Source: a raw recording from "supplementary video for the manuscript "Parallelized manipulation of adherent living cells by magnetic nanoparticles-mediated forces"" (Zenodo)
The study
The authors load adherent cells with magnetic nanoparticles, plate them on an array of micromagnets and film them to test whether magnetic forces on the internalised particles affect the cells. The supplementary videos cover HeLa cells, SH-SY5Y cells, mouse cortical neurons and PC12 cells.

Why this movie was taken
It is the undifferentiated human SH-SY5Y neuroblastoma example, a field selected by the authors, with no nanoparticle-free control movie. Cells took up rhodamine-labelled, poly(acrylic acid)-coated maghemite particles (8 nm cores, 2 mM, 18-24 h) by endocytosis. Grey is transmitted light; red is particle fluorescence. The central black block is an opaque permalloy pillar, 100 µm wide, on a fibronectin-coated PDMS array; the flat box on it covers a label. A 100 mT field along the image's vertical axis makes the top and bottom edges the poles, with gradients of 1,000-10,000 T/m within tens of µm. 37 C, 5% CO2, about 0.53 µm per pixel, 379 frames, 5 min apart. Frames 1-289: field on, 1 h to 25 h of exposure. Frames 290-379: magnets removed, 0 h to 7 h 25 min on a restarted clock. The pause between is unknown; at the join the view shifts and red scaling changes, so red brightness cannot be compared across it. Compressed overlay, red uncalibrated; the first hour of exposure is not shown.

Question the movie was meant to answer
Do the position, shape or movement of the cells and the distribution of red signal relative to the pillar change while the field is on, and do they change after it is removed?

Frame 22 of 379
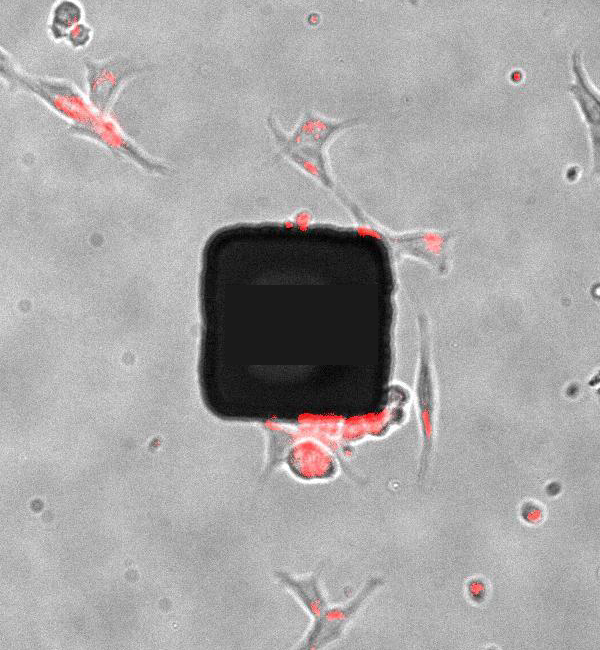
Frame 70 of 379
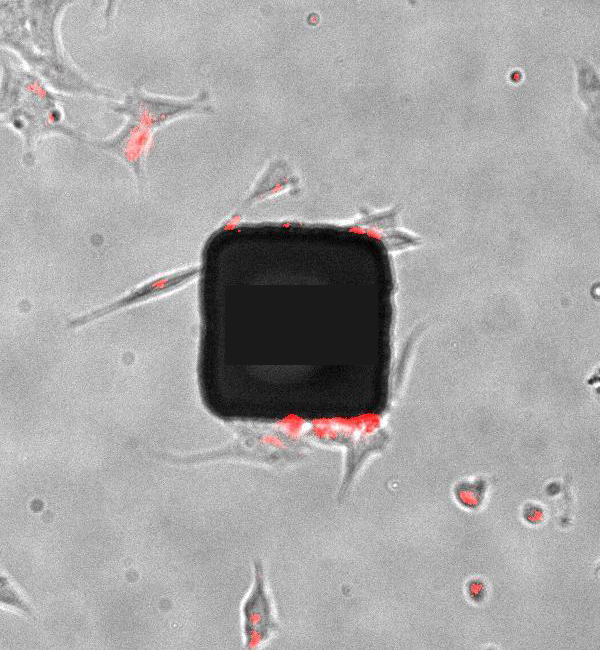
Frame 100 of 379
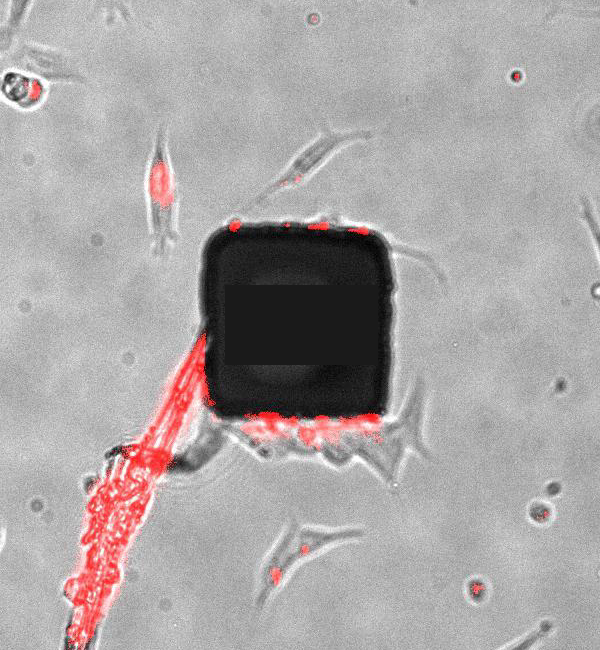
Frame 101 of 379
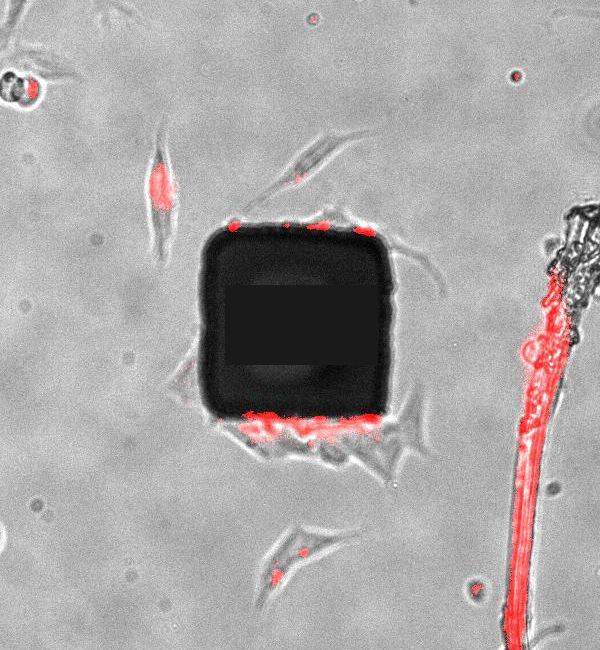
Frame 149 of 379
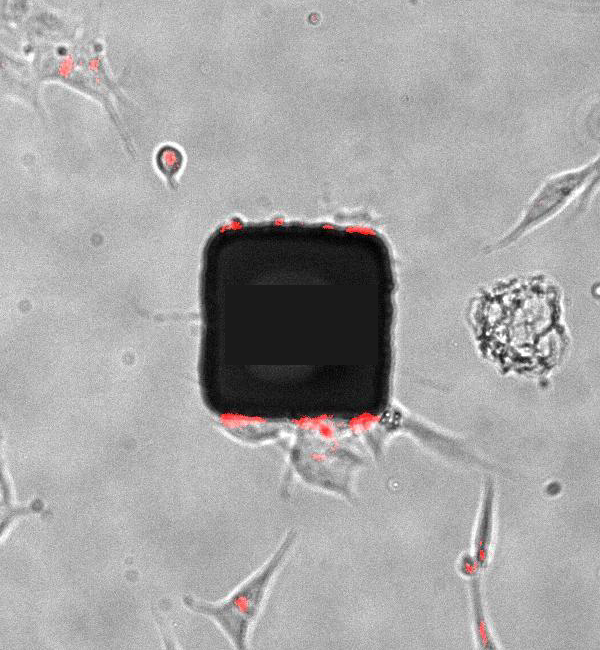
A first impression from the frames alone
Capture has two speeds: rounded or loose loaded bodies jump to a pole within one interval, while cargo in spread cells takes tens of minutes or longer. Seen: labelled bodies or label masses disappear about 25-60 µm out and a match appears on a pole edge within one 5 min step (18-19, 135-136, 155-156, 183-184, probably 240-241). Spread cells at similar distances keep their label for up to about 2 h before it reaches the edge (213-219, 274-284). Known: adhesion and cytoplasmic resistance oppose magnetic force, and rounded cells usually grip less. Inference: attachment state, more than distance or load, gates capture, so the array may act as an adhesion-state sorter. Identity across each 5 min gap is inferred.

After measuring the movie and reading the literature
Loose magnetic cell bodies snap to the magnet
Around one magnet, five loose or splitting particle-loaded bodies seemed to reach a pole from about 27-60 µm away within one five-minute frame, while four of five attached cells' labels that were followed crept inwards far more slowly; why the bodies let go was not tested.

The decisive controls are missing: no unloaded cells, no non-magnetic pillar, no second movie, no images inside the 5 min gaps. What follows is five events around one pillar, in a field chosen by the authors.

All five jumps named by the first reader can be seen, 5 of 5 to the nearer pole, over about 27-60 µm. Label lost and gained agrees closely in two: 18-19, a small round body riding on a spread cell (212 px lost, 214 gained), and 155-156, a detached sphere (144 lost, 170 gained). In the other three it does not: too little arrives at 136, too much at 184 and 241. Of five attached labels followed by eye, four moved 7-17 µm/h; the fifth moved 21 µm in one interval as its cell rounded and contracted. The division into two speeds is therefore a tendency, not a rule.

'Rounded cells jump' also needs narrowing. Only one of five was a whole round cell. Two were small loose bodies, perhaps debris, and two were splitting cells: at 175-181 label flanks a clear band as at metaphase, and after splitting at 183 the poleward part is apparently at the pole at 184; at 135-136 a weakly labelled body stays behind. Three loaded rounded cells did not creep faster than spread ones for 35 min or more before release, so rounding is not sufficient. Loss of the last anchorage is the inferred, untested step.

The field-off control is small and mixed. One rounding loaded cell was not captured in two episodes, though it moved sideways up to 20 µm. The largest one-frame rises of pole label are field-off, from bodies arriving or emerging around the opaque pillar. Sampling at 5 min makes any faster movement look like a jump; occlusion by the pillar, the compressed, thresholded overlay and overlap of cells in one plane distort label sums. These could account for the mismatches, less readily for events 1 and 3.

The likely explanation is ordinary: about 22 pN per cell at 10 µm would move an unattached body at tens of µm/s or more by Stokes' law (my estimate), and suspended loaded cells were measured at 54.7 µm/s elsewhere. The source paper already suggests loose attachment aids capture. What remains new is the one-frame capture of bodies released on the chip. The lead worth a controlled test is that the poleward part carried most label in 2 of 2 splitting events, about 78% and 74%; no comparison divisions were measured.

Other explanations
(a) Contraction or retraction along a tether. For: the 19-24 cell; a dark strand joins the two parts at 184; 20 µm field-off steps. Against: events 1 and 3 travel 43-60 µm with no visible tether to the pole. About 0.15 as main cause overall, 0.35 for event 4.
(b) Unrelated loss and gain. For: 5 min gaps, large debris passing, 3 of 5 inexact matches. Against: 5 of 5 arrive at the nearer pole with a source lost in the same interval; close label match in events 1 and 3. About 0.1.
(c) Medium flow or handling loosens bodies, then the magnet collects them. For: debris passes; the event 3 body has gone by 165 after a fibre at 163. Against: by eye, far debris keeps its place at most jump frames, but it may be stuck, so weak. About 0.15 as trigger, compatible with the main account.
(d) Display or occlusion artefact. For: field-off label steps from behind or on the pillar are larger. Against: each on-field event has a loss seen outside the pillar. About 0.05.
(e) Dying cells or debris rather than healthy rounded cells. For: small bodies in 1 and 5; event 2 body shrinks to a granule; event 3 body vanishes by 165. About 0.6 for at least some, so capture of healthy rounded cells is not shown.

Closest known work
PMC7555211 (opened, most parts): nearest. Same experiment; magnetic capture, loose attachment suggested as raising sensitivity, two neuron speeds; does not separate one-frame jumps from creep or follow division. 
PMC4536140 (opened, passages): suspended loaded fibroblasts at 54.7 µm/s and trapping on micromagnets; cells were free from the start. 
PMC5962660 (opened, passages): review; attraction of non-adherent cells and forces in adherent cells, no jump data seen. 
PMC8946034 (opened; keyword search gave no match): force review. 
Not opened (search openings only): PMC10104879, PMC9106588, PMC7423972, PMC10165398 (lower adhesion or rounding at mitosis or detachment, no magnets); PMC9857180 (gradient field and bacterial division).
Left as new: five apparent one-frame captures of bodies released on the chip, two of them at cell splitting. No direct match found for magnetic bias of cargo at animal cell division; search was limited to titles and abstracts.

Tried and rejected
Pole-band step size as an unbiased jump detector: rejected, the largest steps are field-off and 155->156 is not among the top 14. Automatic detection of round bright-haloed cells: failed (two short tracks although many are visible), so its negatives are not used and rounding cells were picked by eye from montages; the counts are not a census. Event 1 body and crescent tracks latched on to host label: not used. The off-field cluster track failed and was replaced by component lists. Steps 265->266 and 268->269 are label gathering and bodies already at the pole. Corrected from my first draft: event 1's host label was at about 58 µm (38 µm is the adjoining cell); event 4 includes underlying label, so 82% becomes about 78% and its match is inexact.

